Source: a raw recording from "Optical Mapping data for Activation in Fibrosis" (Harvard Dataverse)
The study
The authors optically mapped electrical activation in paced atria from 7 animals, 3 controls and 4 with a history of persistent atrial fibrillation (AF), each paced from four sites, to study activation in relation to atrial fibrosis.

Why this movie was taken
It is one recording of that set, not chosen for what it shows. It views the epicardium of the left atrial roof of an isolated, perfused goat heart after at least 6 months of induced persistent AF; any arrhythmia was shocked away before pacing. Dye: di-4-ANEPPS (voltage); blebbistatin suppresses contraction. Pacing is from the 'left' electrode (appendage side; may not match screen left): regular S1 beats every 500-600 ms, then one premature S2. The excerpt starts just before the last S1; stimulus instants and S2 coupling are unknown. Left panel: raw fluorescence. Right panel: same field, -dF/F against the first 40 ms, black -0.4% to white 4.2%, brighter = depolarised. Field 17 x 17 mm, 85 µm per movie pixel. 500 frames, 2.00 ms each (4 camera frames averaged), 2.762-3.762 s of an 8 s recording. Smoothed, fixed contrast; dim areas are noisy, drift and motion uncorrected.

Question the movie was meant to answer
When and where does the mapped tissue depolarise and recover around the last S1 and the S2, and how does activation travel across the field?

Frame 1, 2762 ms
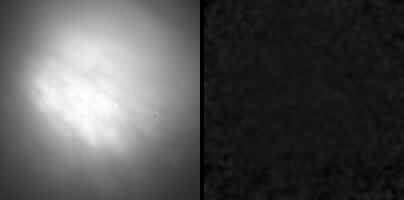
The left atrial roof is a thin sheet of myocytes joined by gap junctions, mostly at their ends. When a paced cell fires, sodium channels open and depolarise it within a millisecond or two, and current passing through the junctions brings its neighbours to threshold. Calcium current then holds the plateau while potassium currents return the membrane to rest, and sodium channels must recover before the cell can fire again. Conduction is normally faster along myocyte bundles than across them. Months of AF are known from other work to shorten atrial refractoriness and can add fibrosis between bundles, which may make activation slower or more tortuous. The last S1 will test conduction in recovered tissue, and the premature S2 will test it when recovery may be incomplete.

At present the mapped atrium appears to be in diastole, with myocytes near resting potential: the di-4-ANEPPS signal is uniformly low, with no depolarised patch or front. Because this frame belongs to the baseline, flatness is partly built in, so the coming frames must confirm rest. The raw fluorescence shows parallel oblique streaks, probably superficial muscle bundles, which offer a possible fast axis for conduction, although deeper layers may run differently.

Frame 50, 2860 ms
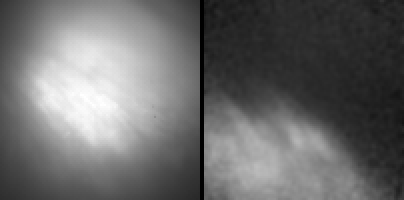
The left atrial roof has left diastole and is now being activated, almost certainly by the last S1. The signal stayed flat to 2828 ms, well past the 40 ms baseline, which confirms the earlier reading of rest. By 2840 ms myocytes at one margin of the field had faintly begun to depolarise. By 2860 ms a broad depolarised region fills nearly a third of the field, so the wave entered from tissue outside it, consistent with the remote electrode.

The wave advances at about 0.5-0.6 m/s, obliquely to the superficial bundles; only the side edge of its front lies parallel to them. That speed is therefore probably a mixture of along-bundle and cross-bundle conduction, and deeper fibres of another orientation could add to it. The edge is uneven: streak-aligned tongues are depolarised while a strip between them lags, probably reflecting weaker side-to-side coupling, although fibrosis cannot be identified here.

Tissue ahead has begun a faint rise, to roughly a tenth of its final amplitude, about as strong several millimetres away as beside the front. Light scattered from the front should fade with distance, so deeper layers may already be activating, although glare cannot be excluded.

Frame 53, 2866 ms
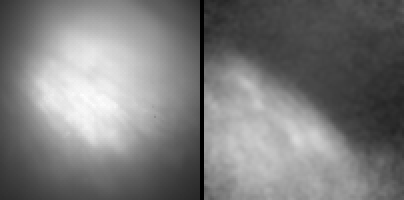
The last S1's wave is now running mainly along the superficial bundles, and cross-bundle spread has slowed. The leading tongue's tip advanced about 4-5 mm along the streaks in 6 ms, roughly 0.7-0.8 m/s. The front's flank moved only about 1-2 mm across them, 0.2-0.3 m/s. This favours strong end-to-end and weaker side-to-side coupling. The earlier oblique speed of about 0.5 m/s lies between the two, as a mixture would.

Myocytes in the lagging strip have depolarised and merged with the tongues, so conduction there was delayed, not blocked. Tissue behind stays depolarised, consistent with early plateau.

The tissue ahead is no longer simply at rest. Its signal has reached about a fifth to a quarter of its final amplitude beyond the flank, and about a third toward the far corner. A rise that is stronger far from this front than beside it cannot come mainly from light scattered by the front. Deeper layers or a second entry are probably activating, while the superficial cells have yet to show a steep upstroke.

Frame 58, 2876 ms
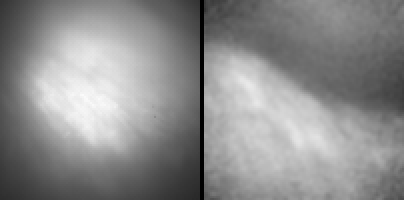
The last S1 is now rounding the end of its slow flank nearest the entry margin. Myocytes there have fired with a steep upstroke, and their front has swept about 4 mm in 10 ms, roughly 0.4 m/s. The sharp, streak-parallel flank beside it crept only 0.6-0.9 mm, below 0.1 m/s, and its upstroke has faded to a thin, weak line. The front therefore bends where the two meet. Such near-standstill in tissue that should be fully recovered suggests poor side-to-side coupling or a current-to-load mismatch along that line. Fibrosis could contribute, but voltage alone cannot show it.

Beyond the flank, the strip is not at rest. Its signal has climbed slowly and evenly to about 40% of its final amplitude without a steep upstroke, while the region at the far margin has reached about 70%. In other hearts, optical upstrokes are slurred because each point sums cells firing at different times through the wall (PMC6798176). The strip's slow foot is therefore probably deeper tissue, or electrotonic current from it, under epicardial cells that have not yet fired. The far region probably reflects a second entry or an earlier deep arrival.

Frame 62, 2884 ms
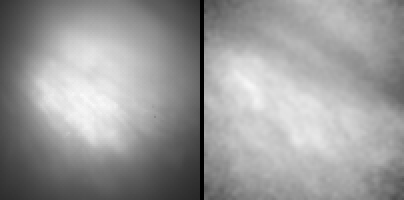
The last S1 has turned around the end of its slow flank and is running back along the bundles beyond it. Just past the flank, myocytes reach their steepest upstroke at about 2876 ms near the entry-side end and about 2884 ms some 8 mm further along, roughly 1 m/s. Cells less than a millimetre away on the near side had fired 12-18 ms earlier, so direct passage across this line was very slow or failed locally. From the flank the upstroke also spreads outward into the strip, about 3-4 mm in 7 ms, or 0.5 m/s.

This steep phase rides on the slow foot already present, which is why the strip appears to fill almost together and the flank's edge blurs in place. By 2882 ms a streak-aligned band has risen inside the strip ahead of the tissue between it and the far region, as fast conduction along a bundle or local input from deeper fibres would produce.

The far region is nearly fully depolarised. A narrow line beside it remains least depolarised, darkest near one margin, and is probably where the two activations will meet. The entry side has barely begun to decline.

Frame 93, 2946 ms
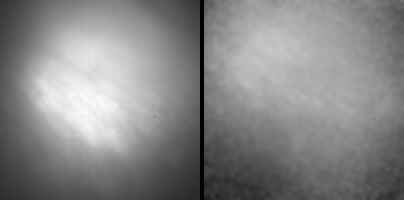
The last S1 has finished activating the roof, and its myocytes are now repolarising. The steep upstroke reached the far end of the flank by about 2887 ms and died out along the narrow line beside the far region by about 2891 ms, where the wave through the strip met the earlier far activation. That tissue was therefore late but excitable, and the field took about 50 ms to activate from the first margin.

Recovery is slow and graded, with no sharp front like the upstroke's. The entry side was already falling by about 2884 ms and is now darkest, at roughly a third of its peak; the rest began to fall from about 2894 ms. Tissue beyond the former slow flank stays more depolarised, at about 80%, so recovery broadly follows activation order. Each myocyte probably repolarises on its own clock as calcium current wanes and potassium currents grow, with coupling smoothing differences between neighbours.

No flat plateau is evident, which refines the "early plateau" reading. A triangular action potential would fit AF remodelling known from other work. The tissue does not shift measurably, so motion is an unlikely cause of the slope. Much of the field remains partly depolarised and is probably still refractory.

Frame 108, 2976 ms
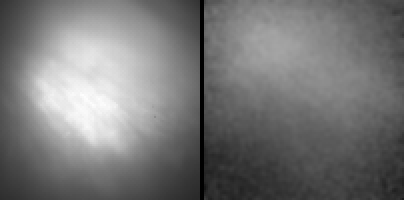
The roof's myocytes are still repolarising from the last S1, and no new upstroke interrupts them, so the S2 has not yet reached this field. The signal falls smoothly everywhere. The zone of lower signal has spread from the early-activated margin by roughly 3-5 mm across the bundles in 30 ms. This is probably staggered recovery rather than a propagating wave: cells that fired earlier are further through their own repolarisation, and gap-junction current blurs the differences.

The transition now lies roughly along the former slow flank, so the S1's delay there has probably contributed to the recovery gradient. The most depolarised tissue is a patch beyond that flank with a streak-parallel extension, still at about two thirds of its peak. Cells toward the far margin are more recovered, at about half.

Even the darkest tissue remains above baseline, about 135 ms after first activation, so recovery appears incomplete unless drift contributes. A premature wave arriving now would probably meet more available sodium channels on the early-activated side.

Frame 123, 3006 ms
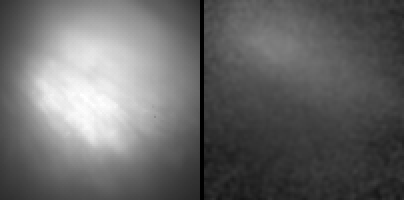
The roof's myocytes are in late repolarisation after the last S1, and the early side is closest to rest. In 30 ms the early-activated side and the far region each lost about 45% of their signal above baseline, whereas the patch beyond the former slow flank lost about 30%. The early side's absolute fall is small because little signal remains, which fits cells entering the slow tail where the outward drive on potassium shrinks. The patch is still descending steeply.

The remaining depolarised tissue is a streak-parallel band that fades in place as the tissue on both sides darkens. Recovery therefore closes in from the early side and from the far margin, echoing the two-sided activation.

Late activation explains only part of the lag. The patch fired about 26-30 ms after the early side, but reached half recovery about 65-75 ms later. Its optical action potential is therefore longer, about 124 ms to half recovery against 78-88 ms, probably from local differences in repolarising current, although its slow upstroke and signal from several layers could distort the comparison.

The darkest tissue still sits slightly above baseline, so full rest is not proven. No new upstroke appears: the S2 has not reached this field.

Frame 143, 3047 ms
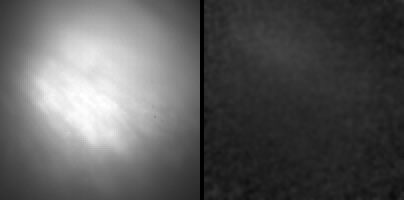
The roof's myocytes are completing repolarisation from the last S1. About 205 ms after first activation most of the mapped tissue is near rest, but the patch beyond the former slow flank still holds roughly a fifth of its peak signal. The early-activated side has kept falling, to about 6% of its peak. This continued decline favours a slow final repolarisation tail over a fixed offset, although drift could still contribute.

The last depolarised band has shrunk in place: its streak-parallel extension fell ahead of the patch, leaving only a faint patch beyond the former slow flank. That patch has lost about 60% of its remaining signal in 41 ms, without any moving edge. Its cells are probably returning to rest mainly through inward-rectifier current, while coupling to recovered neighbours may hasten them.

No new upstroke has appeared. Repolarised does not necessarily mean fully excitable, since sodium channel recovery can lag voltage, and the patch is probably the last region to regain it.

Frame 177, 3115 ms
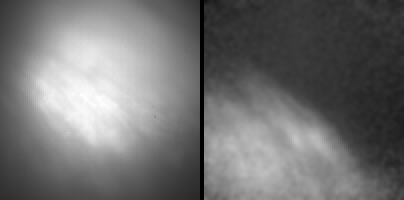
The premature S2 has captured and is now exciting the roof from the same margin as the last S1. By 3069 ms the last patch was down to about a tenth of its peak, and it kept fading, so a slow repolarisation tail fits better than a fixed offset. Myocytes at the margin began depolarising at about 3093 ms, some 252 ms after their S1 activation. Enough of their sodium channels had therefore recovered to sustain conduction.

By 3103 ms a blunt tongue had entered beside a less activated gap. By 3115 ms about a third of the field is depolarised behind a front whose side edge is sharp and streak-parallel. The wave advances obliquely to the bundles at about 0.5 m/s, within roughly 10% of the S1's speed over the same tissue, so no marked slowing is established. Streak-aligned bands separated by lagging strips recur in the same places, favouring a structural cause, probably uneven side-to-side coupling. The tissue ahead has again begun a faint rise at much the same time near and far, which favours deeper activation over light scattered from the front.

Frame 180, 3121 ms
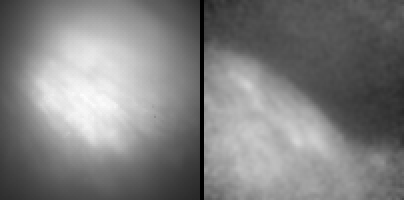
The S2 is repeating the last S1's route: its wave runs quickly along the superficial bundles while its flank nearly stalls across them. The leading edge advanced about 4 mm in 6 ms, roughly 0.7 m/s, and reached the field margin. The flank's sharp edge moved only about 0.6-0.8 mm, near 0.1 m/s. It again suggests weak side-to-side coupling or a current-to-load mismatch, and its return on both beats favours a fixed structural cause over incomplete recovery alone. The lagging gap filled within about 4 ms, so conduction there was again delayed, not blocked.

At the flank's entry-side end, myocytes have depolarised and their front has advanced about 2-3 mm, less distinctly amid noise. The far region is also rising diffusely and has already reached about 40% of its final signal, leaving a darker, slowly rising band beside the flank. This matches the S1 and makes scattered light a less complete explanation, favouring deep or second-entry activation. The far rise began about 20 ms after marginal entry, as it did on the S1, so no additional S2 delay is evident.

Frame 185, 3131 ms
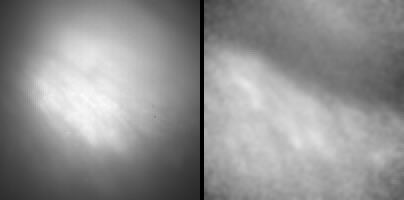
The S2 is now invading the remaining tissue around its slow flank, as the last S1 did. At the flank's entry-side end myocytes have depolarised with a steep upstroke, and their front has advanced about 4 mm in 10 ms, an apparent 0.4 m/s. The upstroke is turning the corner: just beyond the flank it came at about 3127 ms near that end and about 3130 ms some 4 mm further along. The neighbouring flank crept only about 0.3-0.5 mm, near 0.05 m/s, so the corner has opened into a shallow bend. These speeds resemble the S1's, again favouring fixed weak side-to-side coupling over incomplete sodium channel recovery.

Far from this front, a streak-aligned patch near the far margin has reached almost 80% of its final signal, while the strip between stands near half, lowest near one side margin. A local rise separated by a less activated band is hard to explain by scatter alone and supports deep or second-entry activation. The strip's rise was slow and even, so signal or electrotonic current from deeper cells probably contributes. The pattern trails its S1 counterpart by about 253 ms, against 252 ms at entry, so extra S2 delay is about 1 ms at most.

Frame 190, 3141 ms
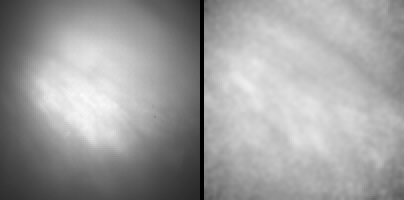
The S2 has swept the strip beyond its slow flank, and nearly all the mapped myocytes are active. After rounding the flank's entry-side end, the steep upstroke ran back along the bundles and reached the opposite end at about 3137 ms, roughly 12 mm in 10 ms, or just over 1 m/s. It also spread outward from the flank across several millimetres of strip. The flank's own edge barely advanced and faded nearly in place, because the strip already stood near half of its final signal before this upstroke arrived.

Within the strip, a streak-aligned band emerged by about 3137 ms, ahead of tissue on either side. This repeats the S1 pattern about 253 ms later and supports fixed anatomy: a line that conducts poorly from side to side, bundles that conduct fast beyond it, and probably deeper fibres that supply the slow early rise, summed from layers firing at slightly different times.

A narrow streak-parallel line beside the far region remains least depolarised, especially near one side margin, and is probably where the two activations meet. Tissue near the entry margin has dimmed slightly, perhaps as repolarisation begins.

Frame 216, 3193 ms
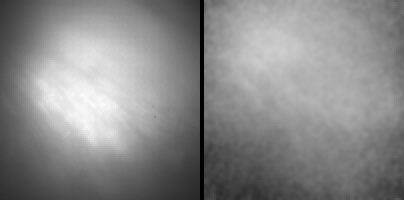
The S2 has finished activating the roof, and its myocytes are repolarising, with the entry side leading. By about 3145-3149 ms the last dark line beside the far region had filled in, so that tissue was late but excitable. The field took about 52 ms to activate from the first rise, the same as the S1, and the midpoints of activation spread over about 35 ms against 34 ms. Prematurity therefore added almost no conduction delay.

Recovery is again graded, with no sharp edge. The signal fell first at the entry margin, and the darker zone has deepened and widened several millimetres into the field. Cells that fired first are probably further through their own potassium-driven repolarisation. The most depolarised tissue is again the patch beyond the former slow flank, fading in place, so late activation combined with longer action potentials, or a stronger dye signal, persists there.

About 100 ms after entry, the pattern resembles the S1's at the same delay, so marked premature shortening is not evident yet. No second upstroke has appeared, and therefore no sign of reentry.

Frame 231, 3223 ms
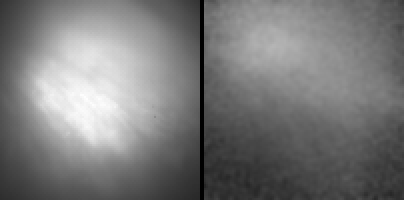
The roof's myocytes are still repolarising from the S2, and the steepest decline has now moved from the entry side into the middle of the field. There the signal above baseline fell by about a third in 30 ms, the largest absolute drop, while the already dark entry margin lost less and the patch beyond the former slow flank lost only about 15% and stayed the most depolarised. Cells at the margin are probably in their late, slow tail, whereas mid-field cells are in the faster phase, with potassium current increasingly outweighing waning calcium current.

The darker zone widened by about 4 mm across the bundles without forming a sharp edge, which fits staggered recovery better than a propagating wave. What remains is the patch and its streak-parallel extension, much as 130 ms after S1 entry, so the S2's delay at the flank, together with slower repolarisation beyond it, has probably recreated the same recovery gradient. Such a gradient could favour block of another early beat, but no new upstroke tests it.

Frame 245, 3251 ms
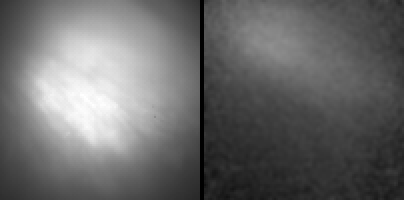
The roof's myocytes are in late repolarisation after the S2, and recovery is now closing in from two sides. Cells toward the far corner have lost a little over 40% of their signal above baseline in 28 ms, whereas the patch beyond the former slow flank has lost only about a quarter. Because the entry side had already darkened, the depolarised tissue is narrowing to a streak-parallel band that fades in place, without a moving edge.

This two-sided recovery echoes the two-sided activation: the far region began rising before the strip between, so its cells probably reached their fast potassium-driven phase earlier. Longer action potentials in the patch probably add to its lag, since activation there was later than at the entry side by only about 30 ms.

About 158 ms after entry, the band resembles the S1's at the same delay, so a structural cause fits better than drift, and prematurity has not obviously shortened repolarisation. The entry side remains slightly above baseline, probably in its slow tail, and no new upstroke appears.

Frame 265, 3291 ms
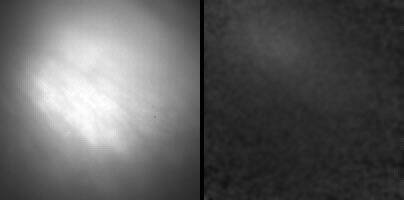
The roof's myocytes are completing repolarisation from the S2, and most of the mapped tissue is near rest about 198 ms after entry. The patch beyond the former slow flank has lost roughly half of its signal above baseline in 40 ms, shrinking in place without a moving edge. Its streak-parallel extension faded first and was barely distinguishable by about 3285 ms. Inward-rectifier current is probably finishing the job, with coupling to recovered neighbours smoothing what remains.

The last S1 left much the same faint patch at about 203 ms. The S2 arrived soon after that S1 recovery, when action potentials are normally expected to shorten, yet no clear shortening appears. Atria remodelled by AF are known from other work to adapt poorly to rate, which could explain this, but low signal and uncorrected drift could hide a modest change. The early side still sits slightly above baseline, and no new upstroke has appeared.

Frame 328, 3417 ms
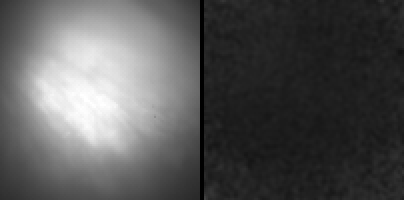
The roof's myocytes have finished repolarising from the S2 and returned to diastole, where inward-rectifier potassium current probably holds them near resting potential. The patch beyond the former slow flank dimmed in place to a faint trace by 3311 ms. It was barely distinguishable by 3333 ms, about 240 ms after entry, and gone by 3355 ms. The S1's patch had faded by a similar delay, so again no clear premature shortening appears.

The early-activated side has also settled close to baseline, so its earlier excess was mostly a slow repolarisation tail rather than lasting drift. The slight unevenness that remains, mainly in dim marginal tissue, is within noise or drift.

No new front has entered by 3417 ms, about 324 ms after S2 entry and well beyond the roughly 250 ms between the two beats. The slow flank therefore delayed both waves without leading to a re-entrant beat here, although one S2 cannot exclude vulnerability at other couplings.

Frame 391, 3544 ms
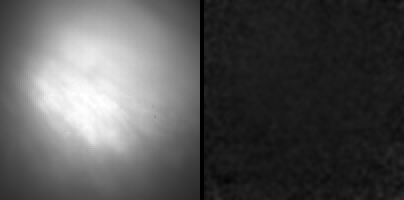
The roof's myocytes stayed in diastole throughout this interval, and no visible activation entered or arose in the mapped tissue up to 3544 ms, about 451 ms after S2 entry. The voltage signal remains close to its pre-S1 level, with no persistent patch or advancing edge. Slight field-wide fluctuations and speckle in the dim margins come and go, so they are better explained by noise or drift than by depolarisation.

The quiet strengthens the earlier reading that the S2 did not initiate re-entry through this field. It also gives no sign of a triggered beat, although a small, subthreshold afterdepolarisation could be hidden in the noise. The pause is still shorter than the 500-600 ms S1 interval, so the absence of another paced or spontaneous wave is unremarkable. Sodium channels have probably recovered from inactivation by now, leaving the tissue excitable but unstimulated, though no new beat tests this.

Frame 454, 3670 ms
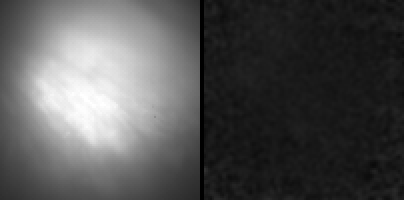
The roof's myocytes remained in diastole, with no visible wave entering or arising up to 3670 ms, about 577 ms after S2 entry. Inward-rectifier current is probably still holding them near resting potential. The signal dipped very slightly across the field around 3628-3648 ms and then partly returned. A shift this small, without an edge or a local origin, fits drift or noise better than hyperpolarisation, and the marginal speckle flickers without moving.

The quiet now extends into the 500-600 ms range of S1 intervals, so the pause is starting to be informative. No paced beat has yet followed the S2, and neither the sinus node nor another focus has visibly excited the roof. Any intrinsic rhythm is therefore probably slower than the drive, perhaps because pacing has suppressed it, as is known from other work. Re-entry through this field looks still less likely, although activity confined elsewhere would be unseen.

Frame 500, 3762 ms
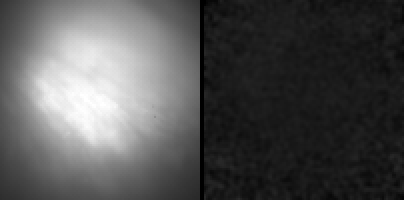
The roof's myocytes stayed in diastole to the end of the excerpt at 3762 ms, about 669 ms after S2 entry, with no visible front or local upstroke. A very slight field-wide dip near 3732 ms reversed by 3762 ms and fits noise or drift.

The quiet now outlasts the longest S1 interval, so no captured drive beat or intrinsic beat has reached this field, and re-entry through it is very unlikely. Why no beat came remains open: pacing may have paused, and any intrinsic pacemaker may be slow or suppressed.

Across the movie, both beats entered at the same margin, ran along superficial bundles, nearly stalled at the same flank, turned around its entry-side end into the strip beyond, and activated the field in about 52 ms. Recovery was last beyond that flank. The S2 repeated this about 252-253 ms after the S1 everywhere. That repetition favours fixed architecture, including uneven coupling and probably deep fibres, over incomplete S2 recovery. Whether fibrosis contributes needs histology.

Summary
The left atrial roof's myocytes conduct by sodium-channel upstrokes and gap-junction current, then repolarise as calcium current wanes and potassium currents dominate. After rest at 2762 ms, the last S1 entered from one margin by 2840 ms. It ran quickly along the superficial bundles and nearly stalled at a streak-parallel flank, while tissue beyond rose slowly and the far side more strongly. The steep upstroke then rounded the flank's entry-side end (2866-2876 ms) and ran back along the bundles beyond it at about 1 m/s; the field was active by about 2892 ms. Recovery was gradual, led by the entry side (2946 ms), and ended beyond the flank, nearly complete by about 3069 ms. The S2 entered at about 3093 ms, 252 ms after the S1, and followed the same route around the same flank (3121-3141 ms), filled the field by about 3145 ms, and left the same late-recovering band (3251 ms). Rest returned by about 3333-3355 ms and lasted to 3762 ms. The repetition favours fixed architecture, probably uneven coupling and deep fibres, over incomplete recovery.

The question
The movie answers most of this. Activation spans about 2840-2892 ms for the S1 and 3093-3145 ms for the S2, with midpoints spread over 34 and 35 ms, so the S2 was slowed by about 1 ms at most. Fronts show fast spread along the bundles (0.7-1 m/s apparent), near-standstill across the flank, and a turn around its end. The two sides of the flank fired 12-18 ms apart within about a millimetre. What the strip's slow early rise and the early far activation come from stays unresolved. Recovery order is visible (2946-3047 and 3193-3333 ms), but low signal and drift blur its end; no motion was detectable. Stimulus times are unknown, so latency cannot be measured, and fibrosis cannot be judged.

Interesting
First, both beats are held up at one line and pivot around its end. This could mark weak lateral coupling, fibrosis or a wall-thickness change. In goats, months of AF add fibrosis mainly in the outer atrial wall and impair transverse conduction there (reviewed in PMC7047215). For the last S1, two control atria paced from the same site activated the same-sized field in about 10-12 ms and another AF atrium took about 39 ms, but so few animals cannot establish a cause. I am confident of the delay and the detour, not their cause. Pacing from the opposite side, with registered histology and connexin staining, would test it.

Second, tissue beyond the flank climbs slowly to about 40% of its signal before its steep upstroke, and the far side rises earlier still. Deep fibres may activate beneath an epicardium that fires later; moderately likely, since a second surface entry or scatter could contribute. Simultaneous endocardial mapping and high-resolution fibre imaging would help.

Third, recovery lasts longest beyond the flank. Late activation (about 30 ms) explains less than half of a 65-75 ms lag; optical action potentials there also last longer, about 124 ms to half recovery against 78-88 ms. The S2's action potentials shorten by no more than about 8 ms, depending on the baseline, and remodelling could blunt rate adaptation. The pattern is clear, but its cause is uncertain. Ratiometric action potential maps across several S2 couplings, with control atria, would separate these.

